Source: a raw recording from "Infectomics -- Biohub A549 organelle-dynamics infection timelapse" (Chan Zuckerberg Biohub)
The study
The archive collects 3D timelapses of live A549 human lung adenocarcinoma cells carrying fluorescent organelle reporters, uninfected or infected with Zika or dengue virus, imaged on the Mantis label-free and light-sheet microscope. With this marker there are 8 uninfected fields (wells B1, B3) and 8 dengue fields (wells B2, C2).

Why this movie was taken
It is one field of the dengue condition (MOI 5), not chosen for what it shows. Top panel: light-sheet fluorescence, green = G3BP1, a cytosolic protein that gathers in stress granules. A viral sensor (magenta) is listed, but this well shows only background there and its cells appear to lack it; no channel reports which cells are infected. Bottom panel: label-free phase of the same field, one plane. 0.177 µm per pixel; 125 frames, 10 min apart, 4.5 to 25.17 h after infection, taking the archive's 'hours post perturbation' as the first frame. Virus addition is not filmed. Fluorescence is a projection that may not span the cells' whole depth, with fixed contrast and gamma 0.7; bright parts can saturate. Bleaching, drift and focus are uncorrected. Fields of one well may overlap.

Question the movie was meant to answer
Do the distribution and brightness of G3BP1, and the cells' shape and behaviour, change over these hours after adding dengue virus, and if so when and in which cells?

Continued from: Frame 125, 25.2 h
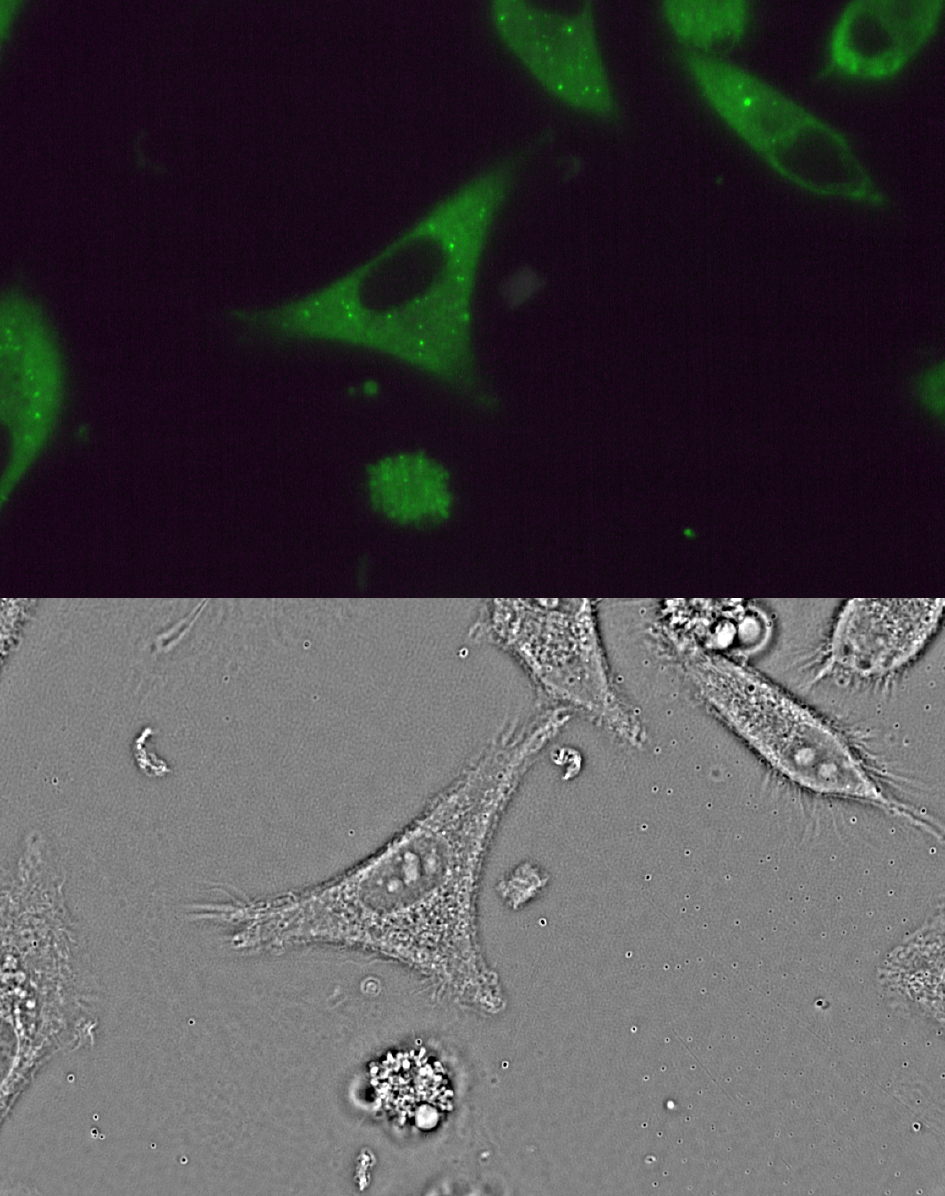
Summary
G3BP1 normally circulates in the cytosol and condenses with stalled mRNA when translation initiation fails, so its puncta suggest translational stress. From 4.5 to about 10 h these A549 cells kept it diffuse while dividing (4.7 h), separating (about 6.5 h) and repeatedly swapping protrusive fronts, apart from faint, brief specks at 9.2 h. Candidate puncta appeared at 11.0 h in a flat cell at the upper edge, from 12.8 h in the upper binucleate cell, and were convincing in four cells by 14.5 h. Condensation was then episodic, and could switch on within ten minutes: the lower older daughter gained puncta at 15.8 h, lost them by 17.5 h and regained them from 20.0 h, while its sister had rounds from 18.2 and 23.7 h and the compact cell from 14.3 and about 24 h. Most G3BP1 stayed diffuse. The right-hand cell divided at 14.2 h. The upper binucleate cell rounded at 19.8 h and later blistered, the lower older daughter rounded and blebbed at 21.8 h, and the flat cell collapsed in the same way by 22.2 h; apoptosis is likely for the daughter and possible for the others.

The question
The movie answers this partly. G3BP1 distribution changes in a subset of cells: it is diffuse at 4.5 and 8.0 h, shows first candidates at 11.0 h, and forms clear puncta at 15.5 and 25.2 h. Two uninfected fields from one well, imaged in the same way, keep spread cells essentially smooth through 25.2 h, so light exposure alone is an unlikely cause. A second field of this dengue well holds a cell with many puncta from about 12 h to the end, and a dengue field in another well also gains puncta late. The puncta therefore go with the dengue condition, though few wells were compared and infected cells here are unmarked. In the field with the viral sensor, many cells with sensor signal in their nuclei stay smooth, so puncta alone would not count infected cells. Brightness falls across nearly all cells, and in the uninfected fields too, so bleaching is likely and lower abundance cannot be shown; early saturation could also have hidden small puncta. Shape changes continuously from the start, as in ordinary migration and division, whereas collapse begins late (19.8 to 22.2 h). An uninfected field also holds blebbing bodies from its first frame, so death is not specific to dengue.

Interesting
1. Sister cells condensed G3BP1 out of phase. This could reflect cell-autonomous cycles of eIF2α phosphorylation and dephosphorylation, as described for hepatitis C (PMC4996823). However, in dengue-infected Huh7 cells host translation fell while eIF2α phosphorylation stayed basal and granules were suppressed (PMC5225315), so diffuse G3BP1 need not mean normal translation. I am confident of the asynchrony and unsure of the cause. Through-depth imaging with a translation reporter, PKR knockout and later staining for dengue protein would test it.

2. Those sisters met different fates: one probably died during its second round of puncta, while the other remained spread through its own. The upper binucleate cell carried puncta for about seven hours before rounding, yet the compact and left-edge cells survived theirs. Death may depend on viral load or unresolved stress rather than on puncta themselves. Confidence is moderate for the daughter's apoptosis and low for the cause. A live caspase reporter with a working infection sensor, across many sister pairs, would help.

3. The elongated cell ended with one large focus, while its neighbours held many small ones. Small granules may have fused, or an aggregate may have formed. Confidence is low, from one cell. Photobleaching recovery, cycloheximide (which dissolves typical stress granules) and poly(A) RNA staining would distinguish these.

